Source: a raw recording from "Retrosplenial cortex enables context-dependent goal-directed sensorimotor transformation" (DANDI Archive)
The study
Thirsty head-fixed mice learn to lick for water within 1 s of a brief single-whisker deflection, but only while one of two background noises plays; licking after a tone is always rewarded. The authors ask how context changes the flow of cortical activity from sensation to movement.

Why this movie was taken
It is one of many recordings of left dorsal cortex through the cleared skull, from calcium-indicator mice and calcium-insensitive controls. This awake mouse has GCaMP6f in layer 2/3 excitatory neurons (line inferred); brighter means more population calcium, but blood volume also alters brightness. One dF/F panel, black -1.9% to white +4.0%, relative to each pixel's 25th percentile in the clip. Anterior right, lateral up, midline along the bottom; the top right corner is outside the brain. Brown noise (whisker rewarded). Whisker deflections at 2.9 s (no lick), 11.7 s (first lick about 12.3 s, water) and 21.8 s (no lick); no-stimulus trial at 29.1 s (no lick). Other movements are unlisted. 200 frames, 0.15 s apart, each averaging 15 raw frames; lightly smoothed, enlarged 2x, no haemodynamic or motion correction. Pixels 27.8 µm, probably as displayed. Single cells are not resolved.

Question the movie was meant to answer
Does cortical fluorescence change around whisker deflections, licking and the periods between them, and if so where and when?

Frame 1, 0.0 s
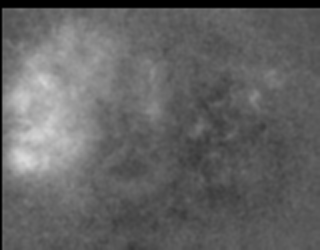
The film shows left dorsal cortex in an awake, head-fixed mouse, where excitatory layer 2/3 neurons carry GCaMP6f. When these cells fire, calcium enters and the indicator brightens, so each point reports the pooled activity of many cell bodies and their processes. Visual and retrosplenial cortex lie posteriorly, whisker and other body-map somatosensory areas lie centrally and laterally, and motor and frontal areas lie anteriorly. From other work, a whisker deflection reaches the contralateral barrel cortex through brainstem and thalamus within tens of milliseconds, then spreads to secondary somatosensory and whisker motor cortex. Licking recruits anterior and tongue-jaw motor areas and often much of the dorsal cortex. Here brown noise signals that a lick to the whisker will be rewarded, so the question is when sensation is followed by action.

Now, 2.9 s before the first deflection, the cortex is already active. Posterior cortex, probably primary visual cortex and its neighbours, is raised well above its baseline in a broad, patchy domain, while midline retrosplenial and most frontal cortex stay near baseline. Only a faint central strip, probably somatosensory, and small anterior spots stand out. This is ongoing activity, perhaps linked to arousal or unlisted movement, though blood-volume changes could contribute.

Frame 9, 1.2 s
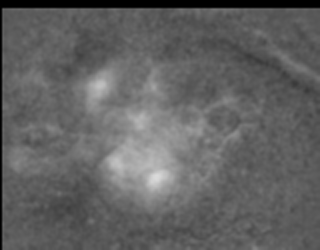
Activity leaves posterior cortex and reappears in central, body-map cortex, all before any whisker deflection. A compact posterolateral area flares abruptly at 0.3 s, up to about 4%, and declines from then on; it lies where the atlas places auditory cortex and where a tone excites this mouse in another recording, so it is probably auditory. The posterior, probably visual, domain fades over the same half second. Small foci in the barrel field follow at 0.6-0.9 s. By 1.1 s a broad medial-central patch has risen, and at 1.2 s it holds a bright focus, with a separate one laterally, between the expected primary and secondary whisker areas. These sub-second, focal changes favour calcium over slower blood-volume changes.

The medial patch probably includes limb and trunk sensorimotor cortex, so a spontaneous body movement with its sensory feedback is a plausible cause. Paired light and dark edges along vessels and the anterolateral border, appearing with it, show that the tissue shifted; they are not neural signals, but they support movement. The sequence could be a travelling wave or separate areas activating in turn.

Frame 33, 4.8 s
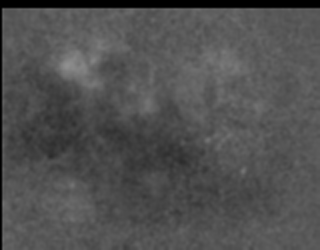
Medial sensorimotor cortex completes a strong burst, and activity then alternates between posterior and central areas, with only a small, ambiguous change after the unlicked deflection at 2.9 s. The medial limb and trunk patch peaks near 4% at 1.4 s, together with the lateral focus, and is gone by 2.0 s. The probable visual areas reactivate by 1.8 s while the medial patch drops below baseline.

At 3.0 s, just after the deflection, an arc curves from barrel cortex toward medial and face somatosensory cortex, and the barrel site rises by about 0.7%. A barrel response is plausible, but about one in eight moments without a deflection shows as large a rise, so this single trial cannot assign it to the whisker. At 3.6-3.8 s the probable auditory area flares while a central focus is active. At 3.9 s sensorimotor and frontal cortex jump together, with a dark anterolateral spot that suggests tissue motion; the rise then wanes and has collapsed by 4.8 s. It is too late for the first sensory volley and comes without licking, so unlisted movement or arousal is likelier.

Visual cortex stays below baseline from about 3.3 s, probably through reduced firing plus delayed blood absorption.

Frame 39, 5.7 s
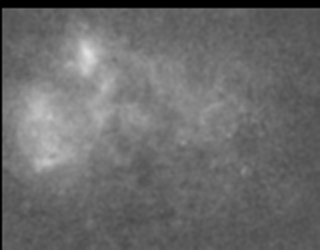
Posterior and lateral cortex reactivate in sequence, about 2 s after the unlicked deflection and with no listed event to drive them. The posterolateral, probably auditory, area flares within about 0.15 s and peaks at 5.0-5.1 s. It weakens by 5.3 s, then a smaller focus slightly anterior sharpens and regains nearly the same brightness by 5.7 s, so the area is driven twice within a second. Such rapid, local changes point to synchronous firing reported by GCaMP6f rather than blood volume.

As the first flare fades, the probable primary visual domain climbs over roughly half a second. An arc of central, probably somatosensory, cortex joins from 5.4 s, with weak activity reaching toward motor cortex. A dimmer gap initially separates the lateral and visual domains, so linked areas activating in turn fits better than one continuous wave. The order also varies: visual activity preceded the lateral flare at the start, but follows it here. Medial sensorimotor cortex recovers slowly from its dip, probably through returning activity and waning blood absorption. Arousal or unlisted movement remains a possible cause.

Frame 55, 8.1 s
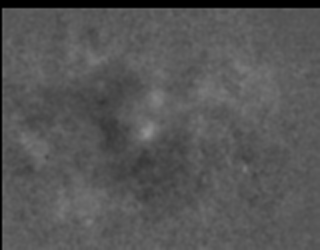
Dorsal cortex repeats an earlier pattern without any listed stimulus. At 6.2 s a medial sensorimotor band joins the still active visual domain, with slightly displaced vessel edges suggesting body movement. By 6.5 s the band has largely collapsed, leaving a compact central focus, probably somatosensory. The posterolateral area then flares strongly by 6.9 s. At 7.2 s a V-shaped medial sensorimotor band surges to about 3%, alongside displaced vessel and border edges that again point to movement, and it fades by 7.7 s. Visual cortex takes over at 7.7-8.0 s, then shuts off within about 0.15 s, leaving only small central foci and faint frontal and posteromedial activity at 8.1 s.

The same order, posterolateral flare with a central focus and then sensorimotor activation and collapse, occurred at 3.6-4.8 s. Its return here weakens any link between that episode and the whisker deflection. Tissue motion accompanies both sensorimotor surges, so unlisted movement may pace them.

Visual cortex falls below baseline about 0.7 s after its 5.9 s peak, and medial sensorimotor cortex does so after its own peak, which fits reduced firing plus delayed blood absorption. Visual cortex is active again within a second, so its dip was not a lasting blood shadow.

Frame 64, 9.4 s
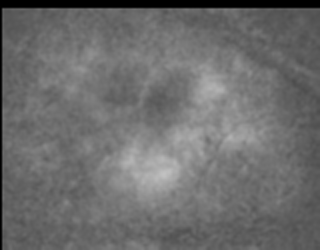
Activity again passes from posterior to sensorimotor cortex, still more than 2 s before the next whisker deflection. By 8.4 s the posterolateral area and the probable visual domain are raised together, whereas earlier one led the other, so their order is not fixed. The small central, probably somatosensory, focus enlarges until 8.7 s and then fades, while a new anterolateral focus, probably face cortex near the tongue and jaw area, grows and persists to 9.4 s. The posterolateral area flares briefly at 9.15 s and is already fading at 9.3 s.

Medial sensorimotor cortex begins to rise by 9.0 s, before displaced vessel edges at 9.3 s reveal tissue motion, and is strongly active by 9.4 s with patches extending toward motor cortex. This order fits activity preparing or starting a movement, then sensory feedback, though a smaller, earlier movement could be hidden.

Visual cortex falls from about 1% to below baseline between 8.7 and 8.85 s while central cortex hardly changes. Such a quick, local drop is hard to explain by blood volume, so reduced firing probably contributes more. Its rise at 9.4 s comes with a broad brightening during the tissue motion and is a less certain sign of renewed firing.

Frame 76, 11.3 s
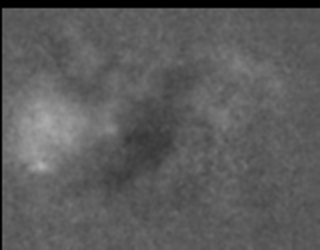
Medial sensorimotor cortex activates a second time, about 1 s after the first, and then gives way to visual cortex just before the next whisker deflection. After 9.4 s its activity shrinks to a weak band, while small foci appear in the posterolateral area and the probable visual domain. At 10.4 s sensorimotor cortex is strongly raised again, with displaced vessel edges, so activation and tissue motion again coincide, as expected from body movement. The probable auditory area dims at that moment. A separate focus just anteromedial to it, close to secondary whisker somatosensory cortex, then flares at 10.7 s while two medial foci persist; these largely collapse by 10.9 s as visual cortex rises and consolidates.

At 11.3 s a central-to-posteromedial band is below baseline. It only partly overlaps the recent medial activity, and its central part was already dark at 10.7 s, so delayed blood absorption from that patch alone explains it poorly; reduced local firing may contribute. A similar state, visual focus with low sensorimotor signal, preceded the unlicked deflection, so this pattern alone probably does not determine licking. Rebound from the dip could mimic a whisker response.

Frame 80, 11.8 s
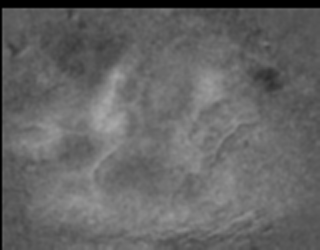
Central cortex activates right after the 11.7 s deflection and about 0.5 s before the first lick. An elongated patch, in or beside posterior barrel cortex, brightens from about 0.5% to 1.7% between 11.7 and 11.8 s, together with a separate, weaker anterior focus and a broad, modest rise along medial cortex. This timing fits a whisker volley spreading to connected areas, and the barrel site also rose slightly after the 2.9 s deflection. The patch lies outside the 11.3 s dip, so simple rebound explains it poorly. The case remains uncertain: weak foci already occupied this site from 11.4 s, and displaced vessel edges at 11.8 s reveal movement, which could add sensorimotor activity and false signal, including the small dark anterolateral spot.

Before the stimulus, visual cortex loses its activity within about 0.15 s, is below baseline at 11.6 s and partly recovers by 11.7 s, too fast for blood volume alone. The probable auditory area dips deeply at 11.6-11.7 s although it had not flared in the preceding second, so reduced firing is a likelier cause there than blood following local activity.

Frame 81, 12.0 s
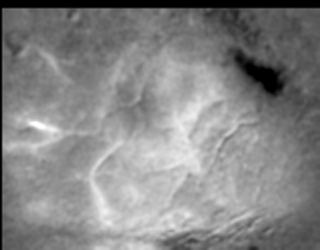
Activity broadens from the focal central response to a sensorimotor state about 0.3 s before the first detected lick. The patch in or beside posterior barrel cortex keeps its brightness, but its surroundings climb until it no longer stands out. Medial limb and trunk cortex and a more anterior zone, probably forelimb, face and adjoining motor cortex, rise together by nearly 2% within 0.15 s, with a weaker increase toward frontal cortex. A sensory volley joined by movement circuits would look like this, and the broad activity could include lick preparation, whisking or body movement with its feedback.

The medial rise fills much of the territory that was below baseline at 11.3 s, so rebound may contribute. Posterior and lateral cortex rise less, so this is not a uniform brightening.

Tissue motion is now much stronger: vessels and midline stand out as bright lines and the dark anterolateral spot has expanded. A calcium-insensitive mouse shows similar vessel and border changes around rewarded licks, with a broad rise of about 1%, so part of this brightening need not be calcium. Movement has probably begun before the tongue contact. Similar sensorimotor activations occurred earlier without licking, so this pattern is not lick-specific.

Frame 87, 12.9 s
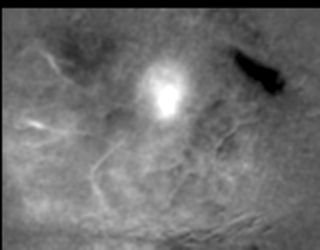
Sensorimotor cortex drives up around the first lick at about 12.3 s, then largely falls silent as a separate central-lateral area fires. Activity in probable limb and face cortex strengthens by 12.2 s and exceeds the display range over a wide area at 12.3-12.4 s, with weaker spread into motor and frontal cortex. The onset before contact fits movement preparation or initiation; the peak could add tongue, jaw, paw and body feedback. The surge shrinks medially by 12.6 s and collapses by 12.9 s, leaving anterior patches dim.

The new compact focus emerges by 12.8 s and intensifies by 12.9 s, between barrel cortex and the tongue and jaw area, so perhaps in snout or mouth somatosensory cortex. In another recording from this mouse the same spot lights up about half a second after the first rewarded lick, after a tone as well as after whisker deflections. Licking, water or face contact is therefore a much likelier cause than the original whisker volley. Its smooth, local growth is unlike the persistent motion edges along vessels.

The posterolateral area darkens from 12.2 s, as sensorimotor cortex rises, so the surge is regional; reduced firing and blood absorption may both contribute.

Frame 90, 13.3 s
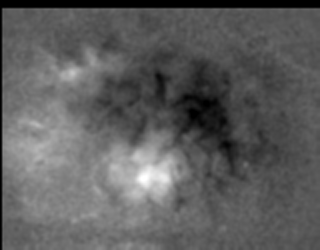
The sensorimotor surge around the first lick is now followed by suppression of its anterior-lateral territory, while activity shifts to medial limb and trunk cortex. The central-lateral focus loses most of its signal by 13.1 s and is gone by 13.3 s, as expected if its neurons stop firing and GCaMP6f releases calcium. Patchy medial activity is present from 13.1 s and consolidates into a bright focus by 13.3 s. This could reflect postural or hindlimb feedback, or internal dynamics.

Probable forelimb and face cortex darkens steadily, about 1 s after its peak. The dip has dark, branching, vessel-like lines, which favours delayed blood-volume absorption, with reduced firing probably contributing. Tissue motion is an unlikely cause of the whole dip: it deepens while the anterolateral dark spot and midline vessel edges fade, suggesting that the brain is settling back.

The posterolateral area recovers, with small foci along its edge by 13.3 s.

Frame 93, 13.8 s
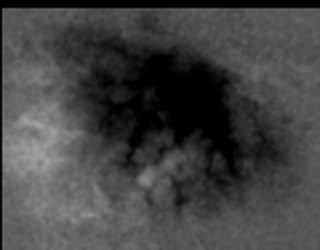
Blood absorption probably now dominates the cortex that surged around the first lick, while the last medial sensorimotor activity dies away. Probable forelimb, face and central somatosensory cortex darkens in every frame and falls below the display range by 13.8 s, about 1.5 s after the surge peaked. In other work, arterioles dilate in response to firing and local blood volume peaks 1-2 s later. Here the steady deepening and widening dark branches along vessels fit that delay, although reduced firing may add to it.

Medial limb and trunk cortex peaks at 13.3-13.5 s, with an arm extending anterolaterally, then narrows and loses most of its signal between 13.7 and 13.8 s. That drop suggests firing stopped and GCaMP6f released calcium, with growing absorption cutting the signal further: dark branches now cross the patch.

The posterolateral recovery was brief, its foci fading by 13.5 s as the adjoining lateral cortex darkens. Visual cortex stays modestly raised, so the loss is regional.

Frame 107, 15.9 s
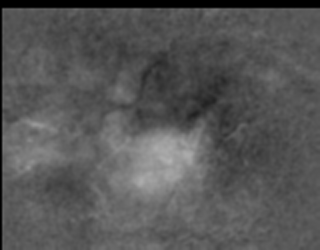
Blood volume probably settles back after the lick-related surge, and then the alternation between visual and sensorimotor cortex resumes. The dip is widest at 14.1 s, when it also swallows the last medial focus and the posterolateral area. It then lifts over about a second, with lateral and posterior cortex recovering first and anterior sensorimotor cortex last. Dark vessel branches outlast the surrounding shadow, some still faintly visible at 15.9 s, which supports dilated vessels absorbing light. Returning activity may also help, as small central somatosensory foci appear from 14.6 s.

Visual cortex strengthens into a compact domain at 14.6-15.2 s, despite the nearby dip, so its neurons are probably firing. A brief posterolateral focus joins at 14.8 s.

Between 15.6 and 15.9 s, medial limb and trunk cortex activates sharply as visual cortex loses much of its signal. The medial area was already near baseline, so this is not simply blood-volume recovery. Displaced vessel edges suggest another body movement, with no listed event to drive it.

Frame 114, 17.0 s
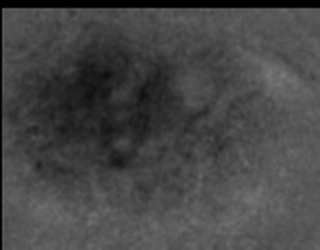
Medial limb and trunk cortex peaks and then falls silent, and suppression follows across posterior and lateral cortex rather than over the patch itself. The patch is strongest at 16.1-16.2 s, with a posteromedial and an anterolateral focus that may be separate body-map areas. Displaced vessel edges are already fading by then, so the signal is mainly calcium, perhaps postural or hindlimb feedback after the movement. It declines through 16.6 s and is near baseline by 16.8 s, as expected when firing stops and GCaMP6f releases calcium.

The posterolateral area dips at 16.1-16.5 s while the medial patch is active, then briefly recovers. Visual foci persist to 16.6 s, leaving one small focus at 16.8 s.

By 17.0 s, lateral, central and visual cortex darken together, deepening sharply within about 0.15 s. The mismatch with the medial patch argues against blood volume simply following that activity, and reduced firing is possible. Speed alone does not decide it, because the cortex of calcium-insensitive mice also shows broad changes this large within 0.15 s, from blood, movement or stray light. A faint anterolateral rise, from about 16.6 s, could be face or motor activity, or residual edge motion.

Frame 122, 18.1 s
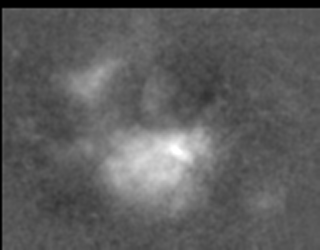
Cortex leaves a deep, migrating suppression and enters another medial sensorimotor activation, with no listed event to drive it. The dip covers lateral, central and visual cortex at 17.1 s, then concentrates in visual cortex by 17.6 s as the other areas recover. Visual cortex is still very dark at 18.0 s but near baseline by 18.1 s. That rapid, local return, of a size not seen in calcium-insensitive mice, and a smooth visual shadow without the branching vessels of the post-lick dip, favour a pause in firing over blood absorption, with returning synaptic drive probably ending it.

At 17.7 s the posterolateral area comes back weakly above baseline, and in the same 0.15 s frame a small central focus and patchy medial activity appear. Medial limb and trunk cortex then surges by 18.0 s, alongside displaced vessel edges, and brightens further at 18.1 s as those edges fade, so calcium probably dominates. Because the lateral and medial signals return together, this episode does not show one area leading the other; a shared release from suppression, arousal or movement would also fit. The onset before visible tissue motion allows movement preparation, though an earlier, smaller movement could be hidden.

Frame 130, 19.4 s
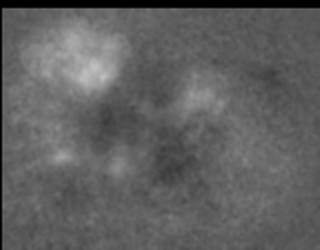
Medial limb and trunk cortex fires, falls quiet and briefly fires again, while lateral cortex stays active throughout. Within the first burst, the strongest activity shifts posteromedially by 18.3 s, perhaps between neighbouring body-map areas, then most of the patch collapses by 18.6 s. The posterolateral activity meanwhile strengthens, joined temporarily by a posterior, probably visual, domain. Its centre moves between probable auditory cortex and the secondary whisker area beside it, and together they remain raised for over a second, as at 5.0-6.0 s, suggesting sustained drive.

Vessel edges and the anterolateral dark spot reveal moderate tissue motion at 18.8 s, weaker than around the licks, just before a weaker medial burst and a broad rise in probable motor cortex at 18.9 s. Movement feedback or a motor command could explain this, although motion contaminates the amplitudes. The medial burst is nearly gone by 19.4 s, when a new anterolateral focus appears in face cortex, near the tongue and jaw area and close to the focus of 9.0-9.4 s.

The medial dip now lies near the 18.1-18.3 s foci, about 1 s later, as expected from delayed blood absorption. A second dip, beside the posterolateral area, had no such prior burst, so reduced firing is likelier there.

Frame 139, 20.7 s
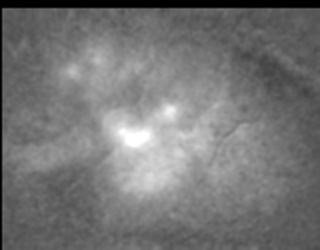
Medial limb and trunk cortex passes from a deep dip to its next strong activation, about 1 s before the next deflection and with no listed event to drive it. The dip deepens and widens by 19.5-19.8 s, then fills gradually through 20.4 s. This slow course, after two medial bursts, fits blood absorption with reduced firing.

Meanwhile, the probable auditory area ends its long activation with a peak near 3% at 19.7-19.8 s, loses most of it by 20.1 s and partly reactivates by 20.3 s, while the probable visual domain broadens. A faint central focus also appears.

At 20.6 s two small posterolateral foci and the medial patch brighten in the same frame, and by 20.7 s sensorimotor cortex surges. A central focus, perhaps trunk or posterior barrel cortex, exceeds the display range, with a smaller neighbour and a broad rise toward motor cortex. A compact focus this bright and fast points to synchronous firing, whereas displaced vessels and a dark anterolateral band reveal tissue motion, milder than around the lick, that may add to the broader rise. Any response at 21.8 s will start from an already active cortex unless this surge subsides.

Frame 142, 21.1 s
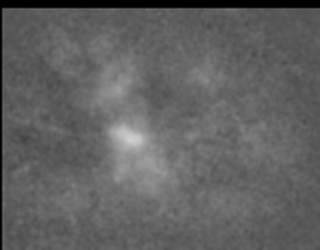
Medial sensorimotor cortex peaks and then shuts down, so most of the surge subsides about 0.7 s before the next deflection. At 20.9 s the central focus and the medial limb and trunk patch strengthen, while the smaller anterolateral neighbour and the rise in motor cortex fade. Displaced vessels and the dark anterolateral band also fade by then, so the peak is mainly calcium, perhaps from feedback after the movement. By 21.1 s the medial patch has lost more than half of its signal, but the central focus is still clear at nearly 3%, down from above 4%. That fall within 0.3 s suggests firing dropped and GCaMP6f released calcium, with some central neurons still active.

The posterolateral activity consolidates nearer central cortex at 20.9 s, in or near secondary whisker cortex, then declines. Visual and posteromedial cortex dip below baseline, deepest at 21.0 s, and largely recover by 21.1 s, too quickly for blood absorption alone; a brief pause in firing is likelier.

If blood volume follows as after the lick, delayed darkening could overlap the response to the 21.8 s deflection.

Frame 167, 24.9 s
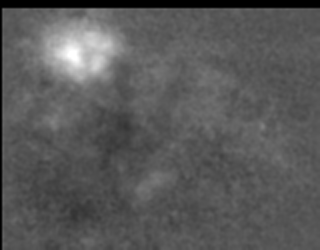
The unlicked 21.8 s deflection is followed by a modest lateral-to-medial band of activity, weaker and briefer than the surge around the first lick. The central focus of 21.1 s never fully disappears, and a medial focus is already growing by 21.6 s. At 21.9-22.1 s activity extends from the probable auditory and whisker areas through barrel cortex to medial limb and trunk cortex; the barrel site climbs from about 0.2 to 1.5% and the medial patch reaches 2%. The timing and site fit a whisker response spreading from barrel cortex, but the preceding foci prevent a secure assignment. Without strong tissue motion or saturation, it is mostly gone by 22.4 s, in keeping with the absence of licking, though this does not show why the mouse withheld it.

Visual cortex, suppressed at 21.8 and 22.5 s, is active at 22.8-23.4 s, when medial cortex joins again; a central arc strengthens by 23.7 s. Central cortex darkens slightly at 22.7-23.0 s, as delayed blood absorption could produce.

After a lull at 24.0-24.3 s, medial and frontal motor cortex activate at 24.6 s, and the posterolateral area fires strongly at 24.8-24.9 s, here following rather than leading sensorimotor cortex. Its several foci suggest synchronous recruitment of neighbouring groups.

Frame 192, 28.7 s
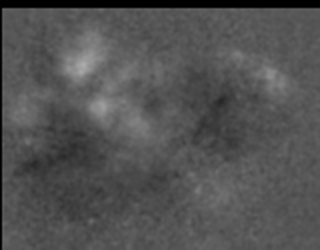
Posterior and sensorimotor cortex keep trading activity without a listed stimulus or lick. The probable auditory area remains active at 25.5 s as the visual domain joins it. At 26.1 s medial limb and trunk cortex fires, with an arm toward anterolateral cortex, while the auditory area is still raised; faint vessel edges appear just before. That patch is gone by 26.7 s. A second posterolateral flare at 27.4 s is followed at 27.6 s by a sensorimotor band running from medial to anterolateral cortex, with clearly displaced border edges, so body movement is a likely companion of this activation. By 28.1 s activity has moved into more anterior sensorimotor cortex, and a posteromedial visual strip brightens. Posterolateral activity precedes sensorimotor activity twice here, but it is present so often that chance could produce this order.

Visual cortex falls from clearly active at 25.9 s to dark at 26.3-26.4 s and stays dark to 26.9 s. The quick start suggests reduced firing, and blood absorption may prolong the dip. Anterior sensorimotor cortex darkens within 0.6 s, so reduced firing probably contributes strongly there too. By 28.7 s, posterolateral, central and anterolateral foci are active just before the no-stimulus trial, so activity during that trial cannot be assumed to start from rest.

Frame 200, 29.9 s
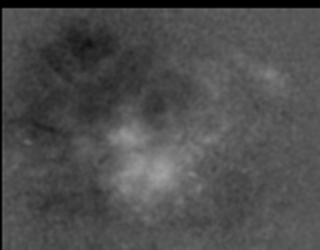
Lateral and central cortex flare strongly around the start of the no-stimulus trial, and sensorimotor cortex follows, so neither a whisker deflection nor a lick is needed for such activity. The flares begin before the trial: at 28.8 s the posterolateral area and a focus in posterior barrel cortex are already strengthening. That focus, above 2%, lies close to the patch seen after the 11.7 s deflection, so this site can activate as strongly without a whisker stimulus. By 29.1 s the posterolateral, probably auditory, area exceeds the display range, and the strongest central activity has shifted nearly 1 mm anteromedially into an elongated focus, with a weaker arc beside it and a rise in medial frontal cortex.

Both flares decline by 29.4 s. Medial limb and trunk cortex, dark at 29.1 s, rises by 29.7 s and forms a patch by 29.9 s. The central focus persists in between, suggesting but not proving relay between linked areas.

The posterolateral area darkens deeply by 29.9 s, about 0.8 s after its peak, probably through reduced firing with growing blood absorption. Fluorescence thus changes around stimuli and licking, but comparably strong local changes fill the periods between them.

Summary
Layer 2/3 excitatory neurons in dorsal cortex fire in regional groups, and GCaMP6f reports their pooled calcium as activity passes between visual, lateral and sensorimotor cortex. Visual cortex is active at 0.0 s. A posterolateral area, probably auditory because a tone excites the same spot in this mouse, flares repeatedly (0.3, 5.1, 6.9, 9.15, 19.7, 24.9, 29.1 s). Medial limb and trunk cortex also activates repeatedly, for example at 1.4, 7.2, 9.4, 16.1, 18.3 and 20.9 s, often with tissue motion that suggests body movement.

Barrel cortex rises by about 0.7-0.9% within 0.3 s of each deflection. After 11.7 s a focus in or near posterior barrel cortex brightens at 11.8 s, sensorimotor activity broadens from 12.0 s and peaks at 12.3-12.4 s around the first lick, and a compact focus between barrel and tongue-jaw cortex follows at 12.9 s. Anterior-lateral cortex then darkens to 14.1 s while medial cortex remains active until about 13.5 s; branching vessel shadows point to delayed blood absorption, which lifts over about a second. After the unlicked 21.8 s deflection a weaker band spreads to medial cortex and peaks at 22.1 s. At 28.7-29.9 s, strong lateral, central and then medial activity occurs without a stimulus or lick.

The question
This movie answers the question partly. Fluorescence clearly changes around the licked trial: a central focus at 11.8 s, a broad sensorimotor rise from 12.0 s and its peak at 12.3-12.4 s, then darkening at 13.3-14.1 s. Taken together, the three deflections are followed by a larger rise at the barrel site than 99% of random triplets of moments, so a small whisker response is likely. In any single trial it cannot be separated from ongoing activity, which changes as strongly at 9.4, 18.0-18.3, 19.7 and 20.7 s and around the no-stimulus trial; the same barrel site lights up unprompted at 28.8 s. The lick-related surge is the largest event, but it is one trial. A calcium-insensitive mouse also brightens broadly around rewarded licks, with bright vessels, so part of the surge is motion and blood. The movie cannot establish how context or sensation leads to movement.

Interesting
1. Probable auditory flares often come before medial sensorimotor activation (3.8 to 3.9, 6.9 to 7.2, 29.1 to 29.9 s), but not always: at 24.6-24.9 s the order reverses. Eight of 13 flares were followed within 1.2 s, against about 6.6 expected by chance, so a fixed sequence is not established. Many more flares, with face, body and pupil video, would decide whether arousal, movement or a network link connects them.

2. Visual cortex dips or recovers quickly (11.3-11.7, 18.0-18.1 s). After the field-wide signal is removed, it changes by up to 1.3% in 0.15 s, against at most 0.4% in two calcium-insensitive mice. I am fairly sure that these local changes are not blood alone, so brief regional pauses in firing are plausible. Simultaneous electrode recording and haemodynamic correction would test this.

3. After the lick surge, anterior-lateral cortex darkens along vessels while medial cortex is still bright (13.3 s). A calcium-insensitive mouse darkens along branching vessels after rewarded licks too, so I am confident that blood contributes strongly and can mask later calcium signals. How much reduced firing adds is unknown; reflectance imaging in this mouse would tell.

4. The compact focus at 12.9 s, perhaps snout or mouth cortex, recurs about half a second after the first rewarded lick in three trials of another recording from this mouse, including a tone trial. It probably reports licking or water rather than the whisker. Unrewarded licks with tongue and jaw video would separate the two.

